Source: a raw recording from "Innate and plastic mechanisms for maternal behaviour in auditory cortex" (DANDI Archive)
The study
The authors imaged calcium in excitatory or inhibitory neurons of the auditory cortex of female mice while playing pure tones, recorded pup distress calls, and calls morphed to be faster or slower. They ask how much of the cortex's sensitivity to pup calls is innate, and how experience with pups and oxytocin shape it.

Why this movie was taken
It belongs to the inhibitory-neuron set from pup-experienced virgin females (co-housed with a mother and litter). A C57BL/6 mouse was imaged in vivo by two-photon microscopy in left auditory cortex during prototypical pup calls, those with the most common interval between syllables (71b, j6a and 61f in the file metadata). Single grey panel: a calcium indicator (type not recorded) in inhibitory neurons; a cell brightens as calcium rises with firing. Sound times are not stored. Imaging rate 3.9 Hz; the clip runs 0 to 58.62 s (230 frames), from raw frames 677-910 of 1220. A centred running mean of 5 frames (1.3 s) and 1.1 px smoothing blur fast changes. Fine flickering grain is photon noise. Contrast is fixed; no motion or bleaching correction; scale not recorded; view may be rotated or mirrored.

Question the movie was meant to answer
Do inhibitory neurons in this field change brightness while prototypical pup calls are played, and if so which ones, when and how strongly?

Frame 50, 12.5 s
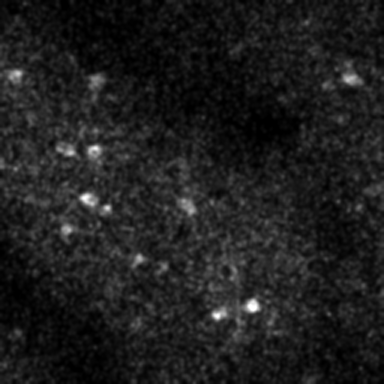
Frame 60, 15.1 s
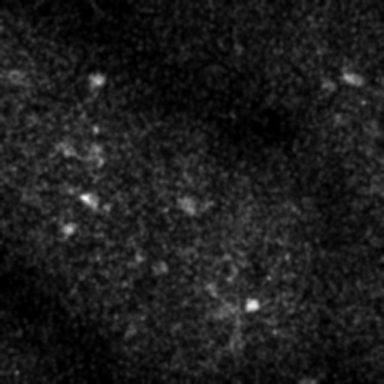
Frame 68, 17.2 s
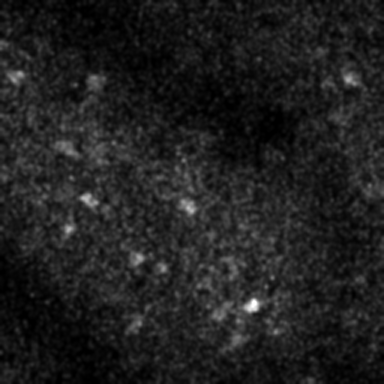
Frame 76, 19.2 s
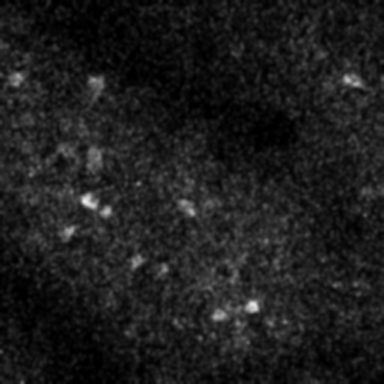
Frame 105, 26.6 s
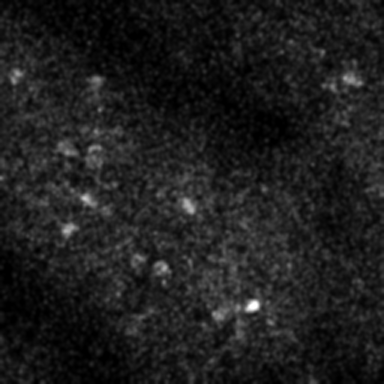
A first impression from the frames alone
A sparse, field-spanning interneuron assembly rises and falls together while nearer cells stay out. In the frames these cells brighten together near 12-14, 19-20, 23, 32.5-38, 43 and 52 s, and more weakly near 57 s. The lower partner, right beside the upper cell, mostly stays flat. Selection therefore follows something other than distance. In other cortex, interneurons of one class share input or electrical coupling, so a single class driven by arousal, movement or sound is a reasonable inference. The class and the drive are unknown here.

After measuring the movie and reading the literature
Four scattered inhibitory cells brighten just after tissue shifts
In one field of the hearing cortex of a pup-experienced female mouse, four scattered inhibitory cells brightened together repeatedly, usually within a second or two after the imaged tissue shifted slightly, which suggests but does not prove that they follow the animal's own movement or arousal.

First, what could not be tested: call times, running, face, pupil, cell class and the remaining raw frames are absent, so the cause is inferred.

Inhibitory neurons can act as one pool or as intermingled sets. A first reader saw four cells rise and fall together across the field while a near neighbour stayed out. The pixels support the co-activity. After registration and neuropil subtraction all six pairs correlate at 0.78-0.86, and at 0.59-0.81 without the dominant 31-45 s burst, far above a circular-shift null. Of all four-cell sets among 19 cells this has the highest mean, beyond a null that allows for picking it, and sampling non-overlapping averaging windows leaves it unchanged. Distance does not explain it (r -0.01 across cells). The edge is graded: the far cell also joins a second, late group, and the lower partner, though only 0.23 with the upper cell, is not silent.

The image itself shifts by up to two pixels. Each of the four follows these shifts by 0.8-1.0 s, r 0.39-0.64, p=0.005 each, the floor of this test. All nine bursts of the upper cell have a shift 0.3-1.8 s before them, but only 4-8 of 11 shifts are followed by a clear rise, depending on the cell, and two have no burst of the upper cell. One other ROI also passes, one couples negatively, and the lower partner reaches 0.40 without significance. A pixel map at this delay picks out the upper cell, its small neighbour and the top cell, with the far one weaker.

In-plane motion could change these signals by 4-9%, against 110-250% seen. Focus is less secure: a similarity proxy argues against it, but there is no z-stack, and cells coupled to displacement occur in all five other movies, two to eleven of 30, mostly not co-active with each other. Only one, the same mouse in another field, combines a co-active cluster with coupling (4 of 5 members), on two or three events.

I put movement or accompanying arousal at 0.55; sound-evoked activity with a startle at 0.25. Regressing out displacement and image similarity leaves pair correlations of 0.65-0.78, so another shared drive exists.

State-dependent, subtype-correlated interneurons are established in visual cortex and locomotion-locked inhibitory cells in inferior colliculus. The source paper could not be opened; its abstract does not mention this. It is a new case of a known kind. The full recording aligned with call times and running or face video would decide.

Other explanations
1. Call-evoked responses of similarly tuned cells, with a movement or startle to the call (0.25). The decisive test, alignment to call times, cannot be run. For: calls were played. Against: irregular displacement intervals, 2.3-10.3 s, and a plateau of about 8 s. Not excluded.
2. Motion or focus artefact (0.1). In-plane: shifting the mean image by the measured displacements changes these ROIs by 4-9%, against 110-250% seen. Focus: similarity to the mean image, with these cells masked, correlates only 0.22 with the assembly and -0.09 with displacement, and pair r survives its removal. For: displacement-coupled cells occur in every movie, as a depth-dependent focus change could cause, and no second colour or z-stack is available.
3. Shared neuropil or optical spill (0.05). L touches U and could receive light, and neuropil correlates 0.53 with the assembly. T and R are 120-290 px away and r persists after subtraction.
4. Electrical or chemical coupling within one class without a common behavioural drive (0.05). Not testable here.

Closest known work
Nearest opened: PMC9279161 (passages): in mouse V1, spontaneous activity of inhibitory cells is more correlated within subclass, type or subtype, and running/arousal modulation differs by subtype. Same: selective co-active interneurons linked to state. Differs: V1, typed cells, running and pupil measured. Left as new: only the case, auditory cortex of a pup-experienced virgin during calls, with movement merely inferred.
PMC6557841 (passages): subtype-specific network coupling of PV, VIP and SST cells in V1; labelled classes.
PMC5946730 (passages): locomotion raises most Sst and Vip baselines and has diverse effects on Pvalb in V1.
PMC5030095 (passages): locomotion effects on V1 interneurons; its discussion of SST heterogeneity.
PMC6769006 (passages): in inferior colliculus, locomotion-enhanced inhibitory neurons highly correlated with locomotion, others suppressed; auditory but midbrain.
PMC8058405 (passages): states it was unknown whether auditory-cortex VIP cells are activated by locomotion; concludes VIP does not mediate locomotion effects.
PMC6751373 and PMC9683790 (abstracts only): movement and VIP activation in auditory cortex; VIP recruitment by reinforcers.

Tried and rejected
- Library registration failed (version error); own cross-correlation used.
- Bright cells biasing registration: masked estimate agrees, vertical r 0.99.
- One burst driving everything: rejected without 31-45 s.
- Choosing the best set: rejected against a best-set null.
- Frame averaging: the 1.3 s mean is centred, so it cannot create a lead; every-fifth-frame r 0.77-0.88. It does smear onset times and hides motion within a window.
- Neuropil driving the displacement lead: neuropil peaks at r 0.22 near 0.26 s.
- My first p<0.0005 for displacement was too strong: only about 206 distinct shifts exist, so p=0.005.
- Selectivity to four cells alone: weakened by Bd (one-sided), ring (negative) and D's r of 0.40.
- My first statement that displacement coupling repeats in no other movie used cluster means and slow drift; per cell with drift removed it occurs in all five.
- Excerpt: 230 of 1220 raw frames were available; the rest could not be tested.

